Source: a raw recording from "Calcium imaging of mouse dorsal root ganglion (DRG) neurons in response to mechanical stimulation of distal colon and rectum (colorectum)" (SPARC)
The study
The authors record sensory neurons in DRGs still connected to the distal colon and rectum ex vivo, to characterise responses to mechanical and chemical stimulation of the gut and map where the responding neurons lie.

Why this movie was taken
It is one of many recordings, across mice, ganglia and stimuli, and was not chosen for what it shows. It films the L1 DRG of a male mouse (18.1 weeks, zymosan group). VGLUT2 neurons express the calcium sensor GCaMP6f (brighter when calcium rises); widefield. The stimulus, read from the file name, is fluid flow along the colorectal lining (mucosal shear); onset times are not recorded. Only a small share of neurons serve the colon. Top: fluorescence as deposited, reduced in size. Bottom: same field, aligned, each spot's rise over baseline relative to its surroundings (black none, white 4%), lightly smoothed in space and time. It hides field-wide changes; focus shifts, movement or debris can light it up, and rings or crescents during shifts are probably dust. 175 frames, 0 to about 35 s (timing from this mouse's other recordings); one frame in 12 kept, so brief events can be missed. Scale unknown.

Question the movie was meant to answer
Do any neurons in this ganglion change calcium during the recording with mucosal shear, and if so which, when and how strongly?

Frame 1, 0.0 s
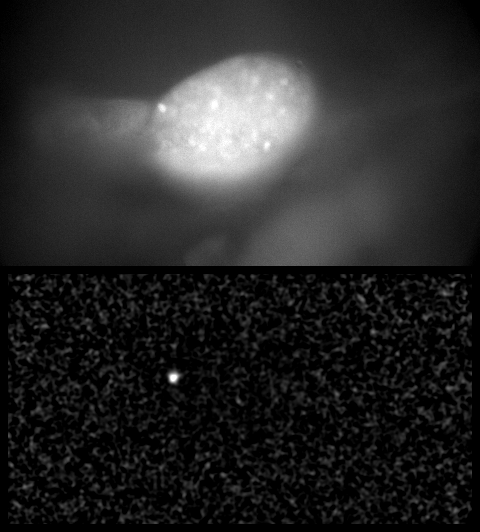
This L1 dorsal root ganglion packs together the cell bodies of sensory neurons, each sending one axon branch to the periphery and another toward the spinal cord. The ganglion is the bright oval, with a dimmer nerve or root joining one end. The few colonic afferents among its neurons have endings in the gut wall. Flow along the mucosa could deform these endings, directly or through epithelial signals, and open mechanically gated channels. If spikes reach the soma, voltage-gated calcium channels open and GCaMP6f brightens, usually outlasting the spikes because calcium clears and the sensor decays slowly. Zymosan is commonly used to sensitise colonic afferents, but one recording cannot test that.

Most VGLUT2 neurons are at rest or steady: the diffuse glow and scattered bright somata report resting calcium, sensor level and depth, not firing. One soma-sized spot at the nerve-joined end, close to a bright cell body, already stands at or above the 4% display limit over its baseline. It is probably a neuron with raised calcium, and its compact, isolated shape argues against a general focus shift. Because it is elevated from the start and shear onset is unknown, it could reflect ongoing spontaneous firing, an earlier stimulus or shear itself; its later time course should help.

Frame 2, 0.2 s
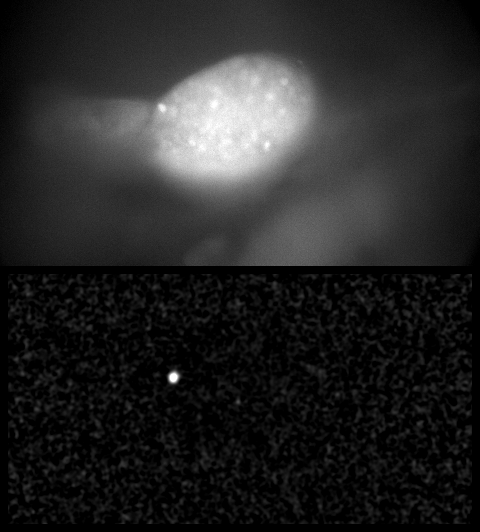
The same neuron at the nerve-joined end is still loading calcium, so it is probably firing now. The rise display is pinned at its limit, but in the unprocessed fluorescence the cell climbs from about 7% to 9-10% above its resting brightness relative to its surroundings in this 0.2 s. In the display the spot also becomes a slightly rounder, soma-sized patch. No other cell has clearly joined it.

A climb this quick needs calcium still entering faster than it is cleared, or GCaMP6f still catching up with an entry just before, so calcium merely left over from a much earlier burst fits less well. The signal stays in one place while the ganglion holds still and the neighbouring somata are steady, which fits activity in a single cell better than movement. A faint point deeper among the other somata is too close to the background flicker to count as a response.

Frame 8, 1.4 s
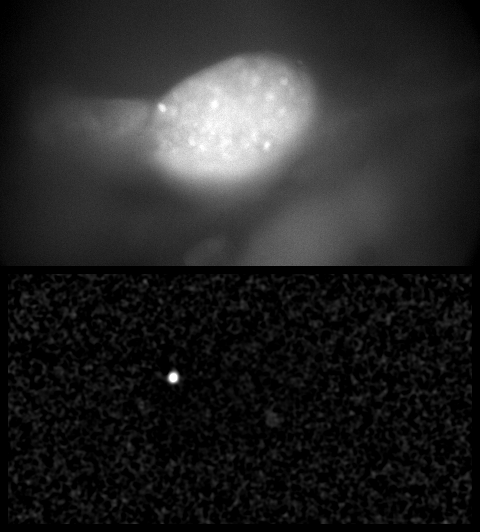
The same neuron keeps its calcium high for more than a second. In the unprocessed fluorescence it peaks at about 11-12% above rest at 0.8 s and is still near 9-10% at 1.4 s, while the rise display stays pinned at its limit. In DRG somata GCaMP6f usually returns to baseline within 1-2 s of a spike (PMC6513768), so a single spike's signal should already be well into its fall, and repeated firing, with entry roughly matching clearance, is more likely. Its soma-sized patch stays fixed, which again fits one cell better than drift.

A second neuron may be starting to respond. Toward the end of the ganglion away from the nerve, beside a bright soma, a faint soma-sized patch appears at about 1.2 s and persists at 1.4 s. It is far weaker than the first signal, about 0.6% over its surroundings, so this could be early calcium entry or a few spikes in a deeper, blurred cell. The tissue is still and the bright soma itself does not change, which makes a focus change less likely. A continued rise would favour activity. The faint point noted at 0.2 s has not grown, consistent with flicker.

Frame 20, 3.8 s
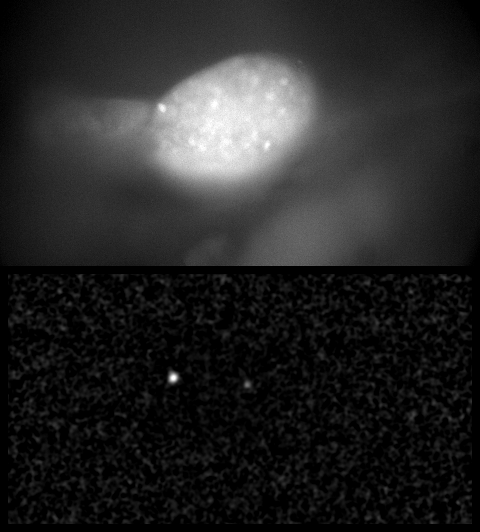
The first neuron, at the nerve-joined end, has now stopped firing or fires much less, and is clearing its calcium. The unprocessed fluorescence stays near 8-10% until 3.0 s, with a second low crest at about 2.2 s that suggests renewed spikes, then drops to about 5-6% by 3.8 s. The saturated display shows the same fall only as a shrinking core with a softer edge. Three seconds of near-steady calcium fits a sustained train of spikes; once it slackens, pumps and mitochondrial uptake lower calcium at this pace.

A different neuron, near the middle of the ganglion, appears to be switching on. A faint patch at 3.4 s becomes a compact, soma-sized spot at 3.8 s, about 1.4% over its surroundings and clearly above the flicker. A modest burst of spikes opening voltage-gated calcium channels would fit. The tissue is still and the neighbours are steady, so a focus change is unlikely. The two cells are out of step, so they need not share a trigger, and shear remains unproven.

The weak patch noted at 1.4 s faded from about 2.2 s without rising further, so it stays tentative.

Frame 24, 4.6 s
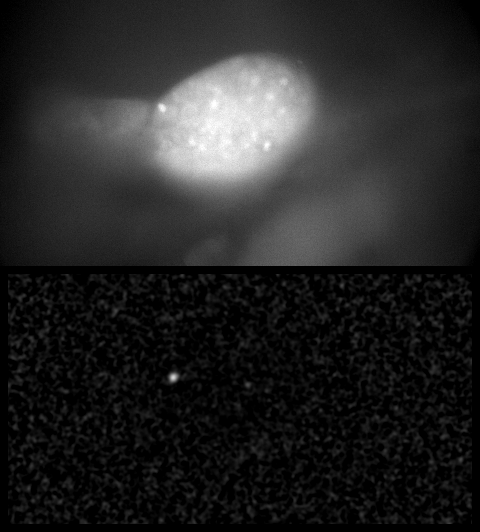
The first neuron, at the nerve-joined end, is still clearing calcium, and its signal is now below the display limit. In the unprocessed fluorescence it falls to about 3% at 4.2 s, half its 3 s level being lost in little more than a second, then lifts slightly at 4.4 s and is still near 4% at 4.6 s, in the same place. A quick drop followed by a slow phase would fit pumps extruding calcium while mitochondria release what they took up earlier. One or a few further spikes could equally explain the small lift.

The mid-ganglion neuron makes a small but clear calcium rise. Its spot peaks at about 4.0 s, near 1.5% over its surroundings, and at 4.6 s it is still a little over half that height, so it is recovering rather than finished. A few spikes without sustained firing would produce this, and recovery at this pace is ordinary for GCaMP6f in a DRG soma. No other soma joins in, so this looks like sparse activity in individual cells, and its link to shear is still open.

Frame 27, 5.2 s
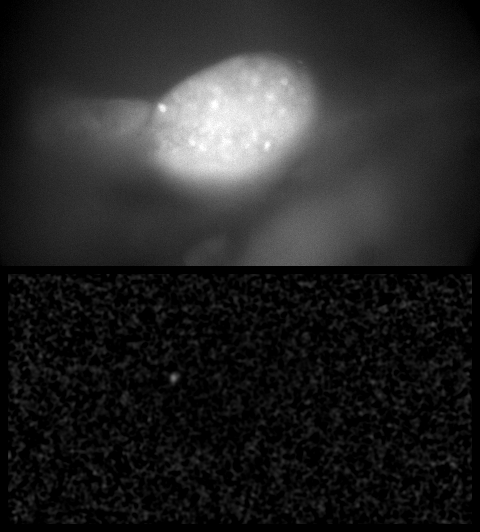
The first neuron, at the nerve-joined end, is now lowering its calcium steadily, so it has probably stopped firing or fires only rarely. Its signal dims in each frame kept from 4.6 s, from a little below the display limit to roughly half of it by 5.2 s, about 2% over its surroundings. The levelling-off noted at 4.6 s was therefore only a brief pause, which weakens the case for a long mitochondrial release phase or sustained low-rate spiking; a few late spikes could have caused it.

Losing nearly half the signal in about 0.6 s is plausible for pumps and exchangers clearing a soma, with calcium unbinding from GCaMP6f adding some lag. The bright soma beside it stays steady, which favours recovery of one cell over a focus change.

The mid-ganglion neuron has sunk into the flicker and no new cell has joined, so the ganglion is returning toward rest. This decay cannot show whether shear triggered the earlier activity.

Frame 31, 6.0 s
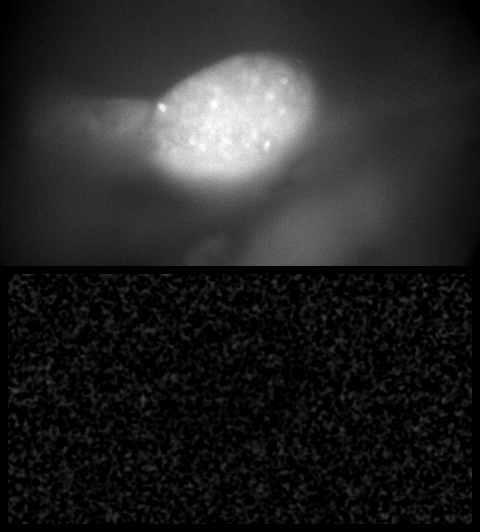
The first neuron, at the nerve-joined end, has now brought its calcium nearly back to baseline, so its burst of activity is probably over. Its signal slides smoothly from about 1.5% over its surroundings at 5.2 s to roughly 0.6% at 6.0 s, barely above the flicker. Counted from about 3 s, when the fall began, recovery has taken some three seconds. GCaMP6f in DRG somata usually returns to baseline within 1-2 s of a spike (PMC6513768), so a large calcium load after a spike train, perhaps with a few late spikes, probably set the pace.

The ganglion also begins to tremble. It holds still until about 5.2 s, then from 5.4 s it jumps back and forth by a few hundredths of a soma-width. This ganglion's other two shear recordings begin to tremble at about the same time, so the movement probably marks the start of flow in the gut, carried along the tissue. If so, the first neuron's burst and the mid-ganglion rise both came before the shear and were spontaneous or left by something earlier. No neuron rises with the onset of the movement.

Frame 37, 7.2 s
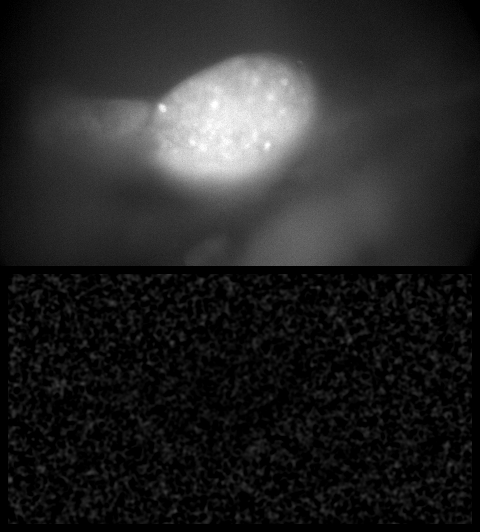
The ganglion stays quiet from 6.0 to 7.2 s, with no neuron raising its calcium detectably while the tissue keeps trembling. The first neuron, at the nerve-joined end, fades the last step into the flicker and does not rebound, which supports its burst having ended rather than paused, and the mid-ganglion neuron also stays within the flicker. The scattered bright somata keep their resting glow, and the faint specks, many of them outside the ganglion, change place from frame to frame as noise does.

If the tremor marks flow, as it probably does, then the first two seconds of shear recruit no visible soma strongly. Mucosal afferents of the colon are usually silent at rest and answer light stroking with a brief burst (PMC6288476), so an onset response should have come about now. The silence is limited evidence, because out-of-focus fluorescence from the crowded somata dilutes each cell's fractional change, and single spikes or deeper neurons firing sparsely could go unseen.

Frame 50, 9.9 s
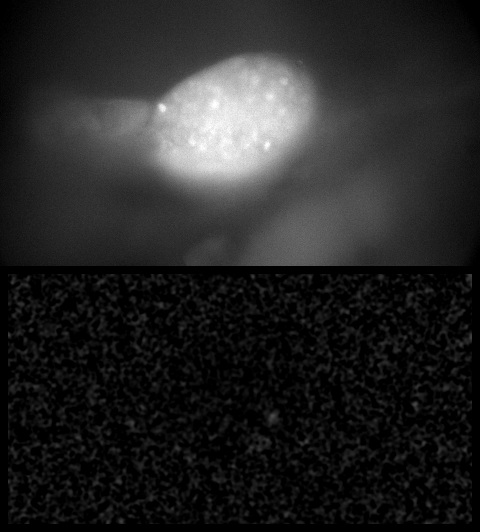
Most of the ganglion stays at rest from 7.2 to about 9.5 s, but by 9.9 s one neuron may be raising its calcium. A faint, soma-sized patch appears beside a bright cell body in the half of the ganglion away from the nerve, at about 1% over its surroundings, and is absent at 9.5 s. It lies where the weak patch of 1.2 to 2.2 s lay. A few spikes in the same deep or dim cell would explain the return to one spot, and the bright soma beside it does not change, which argues against a focus change there. The tissue is trembling now, though, so slight movement is not excluded.

A weaker, more diffuse patch comes and goes nearby, at the ganglion's margin, and looks almost ring-like at 8.4 s. It could be a deep, blurred neuron with low calcium activity, but its shape and unsteadiness during the tremor fit dust or edge movement at least as well, so I would not count it as a response.

The first neuron stays quiet, so any new activity is not a repeat of its burst. One weak cell several seconds into the probable flow does not show a response to it.

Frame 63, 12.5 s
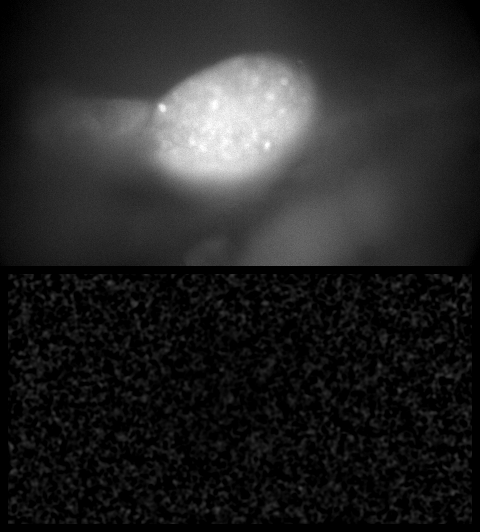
The neuron that seemed to be starting at 9.9 s made only a brief, weak calcium rise. Its patch beside the bright soma is weaker at 10.3 s and lost in the flicker by 10.7 s, about a second in all, so there was no sustained firing. A few spikes followed by ordinary clearance could give so brief a signal, and its match in place to the weak patch near 1.4 s favours one dim cell firing now and then. It remains tentative at this size.

The diffuse patch at the nearby margin keeps flickering in the same place, faintly visible at 10.3, 11.3 and 12.1 s but never building. Because it recurs there, it is probably not pure noise, but small movements of the ganglion's edge or dust explain it at least as well as a deep neuron firing irregularly.

The first and mid-ganglion neurons stay quiet, so by 12.5 s the visible somata are essentially at rest. The ganglion is still trembling, so if that movement marks flow, some seven seconds of shear have produced no strong response here.

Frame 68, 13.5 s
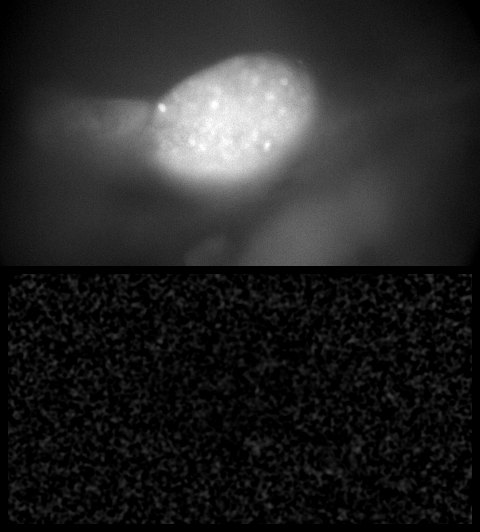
The ganglion stays near rest from 12.5 to 13.5 s, with no neuron raising its calcium clearly above the flicker. The first neuron, at the nerve-joined end, has now been quiet for about seven seconds since its burst faded. It is therefore not bursting strongly every few seconds, although an isolated burst, whether spontaneous or evoked, remains possible. The mid-ganglion neuron and the candidate from 9.9 s also stay silent, and the bright somata keep their steady resting glow.

The diffuse patch near the ganglion's margin is visible again at 13.5 s. At any moment it is little stronger than specks outside the tissue, but it returns to the same place, so it is not random noise. It is as likely to be the trembling tissue edge as a deep neuron, and does not count as a response. If shear is flowing now, it is not driving any visible soma hard enough to detect; colonic afferents firing a few spikes, or lying deeper, could still be missed.

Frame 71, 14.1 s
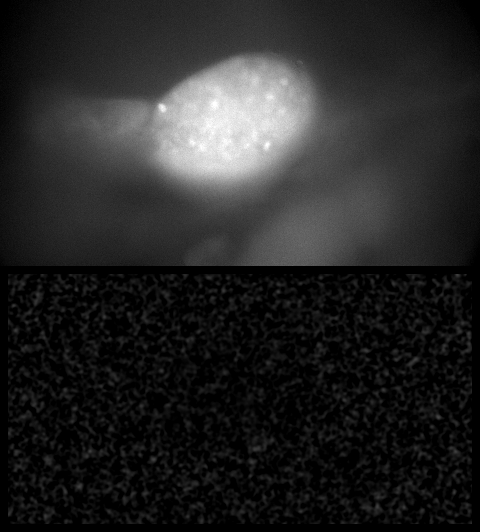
The ganglion's neurons remain near resting calcium from 13.5 to 14.1 s, with no compact, soma-sized rise standing clear of the flicker. The first neuron and the mid-ganglion neuron stay silent, and the bright somata hold a steady resting glow.

The faint patch at the ganglion's margin is present at the same place in each kept frame to 14.1 s. It neither builds nor sharpens into a cell body. A deep neuron with slightly raised calcium, blurred by overlying tissue, could look like this, but so could a slight shift of the curved ganglion edge, where brightness falls off steeply, and the tissue is still trembling. It therefore still does not count as a response, and nothing here points to shear recruiting colonic afferents.

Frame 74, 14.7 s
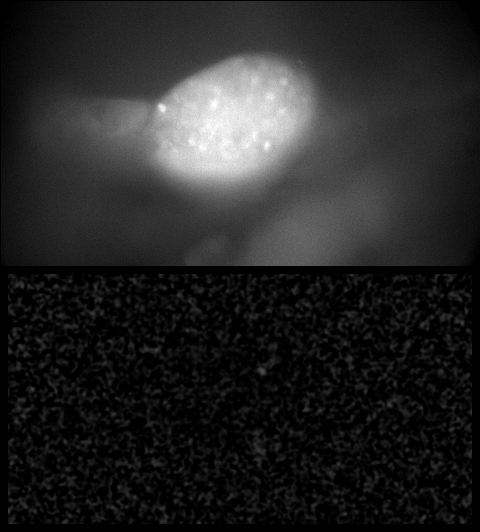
A single neuron in the half of the ganglion away from the nerve is probably starting to raise its calcium. A compact, soma-sized spot is faint at best at 14.3 s, visible at 14.5 s and about 1% over its surroundings at 14.7 s. A few spikes opening voltage-gated calcium channels would produce such a small, local rise. The spot stands between bright cell bodies rather than on the rim of one, and the tremor happens to be weak at this moment, so slight movement is a poorer explanation. It lies several soma-widths from the 9.9 s candidate, so it is a different cell. It needs to hold or keep rising before it counts as more than a tentative event.

The diffuse patch at the ganglion's margin persists without sharpening, and the first neuron stays quiet. One weak cell some nine seconds into the probable flow cannot be called a response to it.

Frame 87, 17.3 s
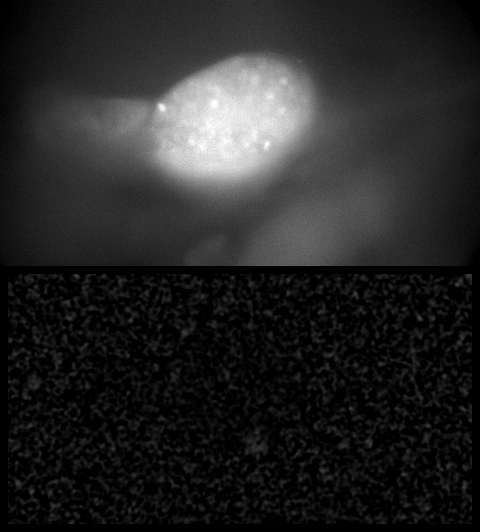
The neuron that began to rise at 14.7 s makes a small, clear calcium event and then recovers. Its spot stays in place at about 1% over its surroundings until about 15.7 s, then halves by 16.1 s and sinks into the flicker. A plateau of about a second before the fall fits several spikes rather than one, followed by ordinary clearance, much like the small mid-ganglion signal near 4 s. It is round, soma-sized and separate from the nearest bright soma, so a focus change there is unlikely, though the size keeps it modest evidence.

The patch at the ganglion's margin outlasts it, clearest at 16.5 and 17.3 s, yet stays diffuse and uneven. It could be a deep, blurred neuron with slightly raised calcium, or the trembling tissue edge. At about 17.1 s the first neuron's position brightens very slightly, about 0.6%, for a few tenths of a second, which is too close to the flicker to call. Nothing suggests shear recruiting several afferents together.

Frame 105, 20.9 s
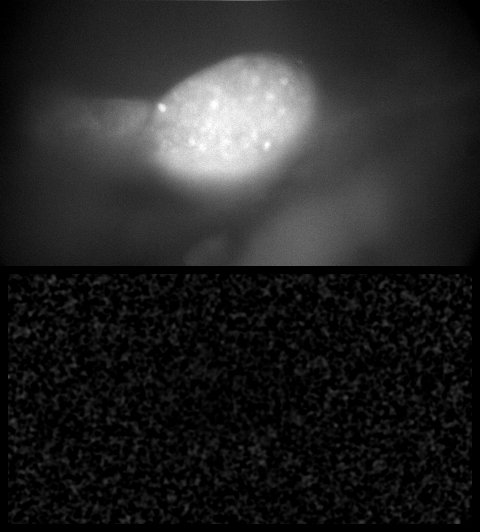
The first neuron, at the nerve-joined end, probably fires again, weakly. A compact spot at exactly the place of the opening burst is absent at 19.1 s, reaches about 1% over its surroundings at 19.5 to 19.7 s (about 2% in the unprocessed fluorescence), and fades over the next second. A fast rise and a decay of about a second is the form of a GCaMP6f transient in a DRG soma, where one spike usually clears within 1-2 s (PMC6513768), so one or a few spikes would suffice. The cell lies about a soma-width from the bright cell body and has no sharp edge of its own to move, so the tremor explains it poorly. It is roughly a sixth of the opening burst.

It comes some 14 s after the tremor began, so if that marks flow, this is activity during shear but not a response to its onset. No other soma joins in. The patch at the ganglion's margin varies in strength without ever sharpening into a soma and is weak by 20.9 s; slow movement of the tissue edge remains as good an explanation as a deep neuron.

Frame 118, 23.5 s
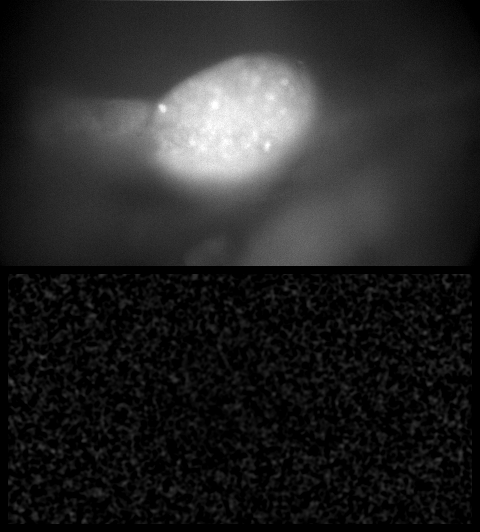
The first neuron, at the nerve-joined end, makes another weak calcium rise within this stretch. A compact spot returns at its position at about 22.9 s, peaks near 0.8% over its surroundings at 23.1 to 23.3 s and is already fading at 23.5 s. With the event near 19.6 s at the same place, it suggests that this cell is firing one or a few spikes every few seconds. That is far weaker than its opening burst, and too small to be certain of each event alone.

The other somata stay near rest. The margin patch is last seen weakly around 21 to 22 s and has then faded; that could be a deep neuron recovering or the tissue edge settling, and the movie cannot separate the two. The flicker within the ganglion is no stronger than outside it, so there is no sign of many afferents becoming slightly active together, although a uniform rise across the field would be hidden. The ganglion is still trembling, so if this is shear, it engages at most this one visible neuron, weakly and without a clear tie to the stimulus.

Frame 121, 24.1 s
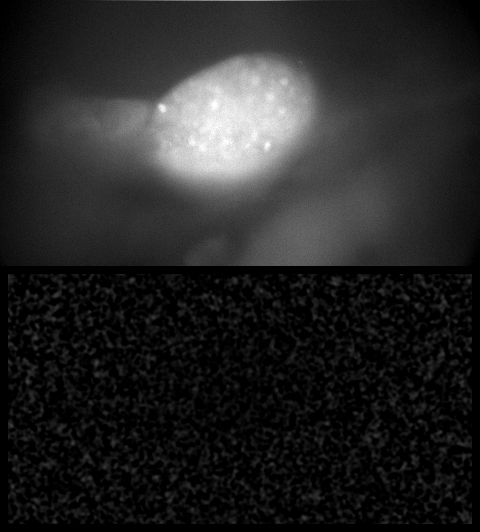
The ganglion's neurons are close to rest from 23.5 to 24.1 s, with no sustained calcium rise in any soma. The first neuron, at the nerve-joined end, is sinking back into the flicker after its weak rise near 23.2 s. Elsewhere the closest to an event is a faint spot, smaller than most somata, among the bright cell bodies in the half of the ganglion away from the nerve. It is slightly above the flicker at 23.7 and 23.9 s, and lost by 24.1 s. One or two spikes could admit that little calcium, but it does not coincide with the candidates of 9.9 or 14.7 s. Smoothing in time can also carry a chance fluctuation across neighbouring frames, and slight movement near a bright soma is possible while the tissue trembles, so I would not count it as a response.

The margin patch is silent. Nothing suggests that shear is recruiting several visible afferents here.

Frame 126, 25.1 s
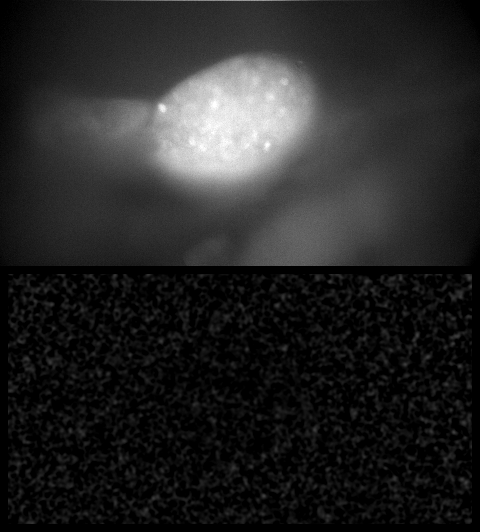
The ganglion's neurons stay near rest from 24.1 to 25.1 s, with no clear calcium rise. The weak candidate seen just before 24.1 s does not return, which fits a chance fluctuation or at most a spike or two already cleared. The first neuron, at the nerve-joined end, has settled into the flicker, and the margin patch is gone. One bright soma toward the end away from the nerve looks faintly brighter by 25.1 s, by about 0.6%; a few spikes or a slight shift of that soma would look alike.

The flicker is, if anything, weaker over the ganglion than in the dim surroundings, as expected where more fluorescence makes the fractional noise smaller. A burst like the first neuron's at the start would therefore stand out clearly in a similarly placed cell. The tissue is still trembling, so flow is probably continuing. The silence argues against strong drive of visible, shallow somata at this stage, but not against a few spikes in deeper colonic afferents.

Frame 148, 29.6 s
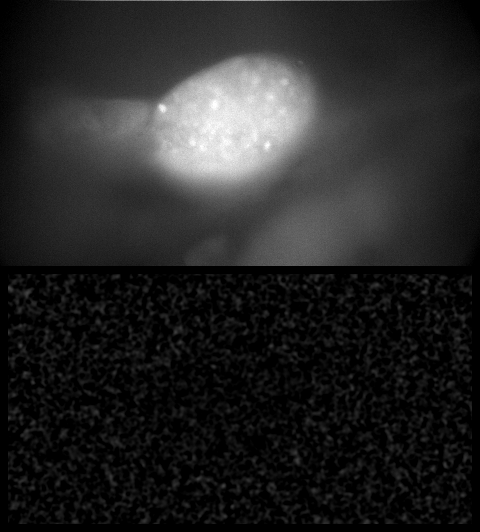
The ganglion stops trembling, and no neuron responds to the change. The back-and-forth movement ends at about 26.6 s, after some 21 s, and by 28 s the tissue is as still as at the start. This ganglion's other two shear recordings fall still at about 27 s, so this probably marks the end of flow. If some afferents had been driven through the shear or answered its end, a change should follow here, and none is seen by 29.6 s.

The nearest thing to an event is a faint spot at a bright cell body toward the end away from the nerve, clearest at 27.4 s. It lies on that soma's rim, a second bright soma shows a matching rim on the same side, and a weak trace lingers. Small displacement as the tissue settles explains this better than spikes, so I would not count it as a response.

The first neuron, at the nerve-joined end, has stayed in the flicker since its weak rise near 23.2 s, and its opening burst has not been repeated at anything like that strength.

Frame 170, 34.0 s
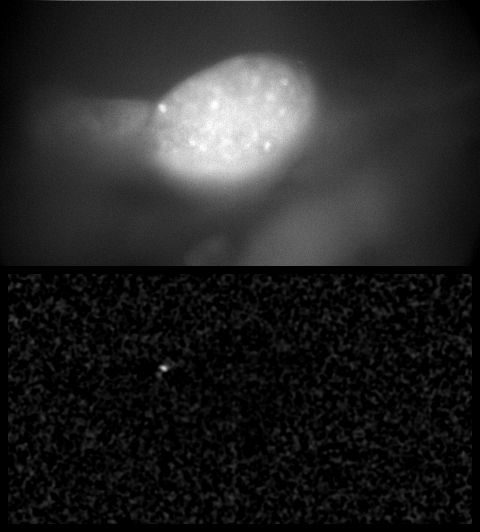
A second neuron at the nerve-joined end is probably raising its calcium, the clearest rise since the opening burst. A compact spot touching the bright cell body brightens faintly from about 31 s, reaches about 1% near 32.5 s, dips, then steps up at 33.8 s and stands at about 3% at its peak by 34.0 s. In the unprocessed fluorescence the step is from about 2% to 5.5% within 0.2 s. A slow ramp followed by an abrupt step fits sparse spikes giving way to a burst.

It is not the first neuron, which lies about a soma-width away and stays dark. Movement of the bright soma is a weaker explanation: the tissue is still, the soma does not dim on its opposite side and other bright somata show no matching change. A local shift is not excluded so close to a bright edge.

The rise begins about four seconds after the tremor stopped. If that was the end of flow, it is either a late after-response or, more simply, spontaneous activity. No other neuron joins in.

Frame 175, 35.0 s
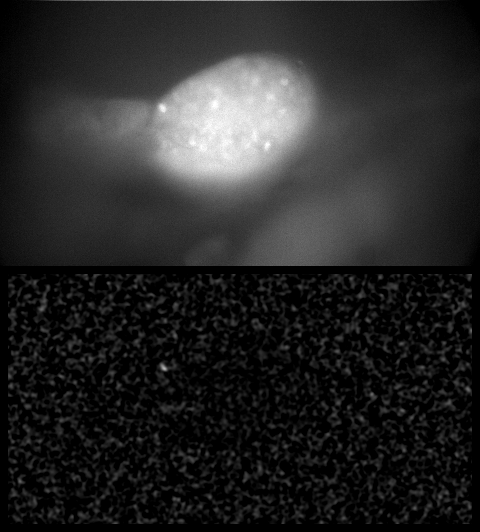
The second neuron, at the nerve-joined end, holds its calcium up almost to the end of the recording. Its signal peaks at about 3.5% over its surroundings near 34.3 s (about 6% in the unprocessed fluorescence, roughly half the opening burst) and slips to about 3% by 35.0 s. A plateau of about a second fits repeated spikes whose calcium entry roughly balances clearance. The slight fall at the end could be early recovery, but flicker rises across the whole field then, probably because smoothing has fewer frames to average, so I would not call it a decline.

The fainter second lobe, on the other side of the bright soma, has no counterpart in the unprocessed fluorescence, so it is probably not a cell.

The first neuron stays silent throughout. The tissue is still, and the probable end of flow is some eight seconds past, so this activity has no evident link to shear.

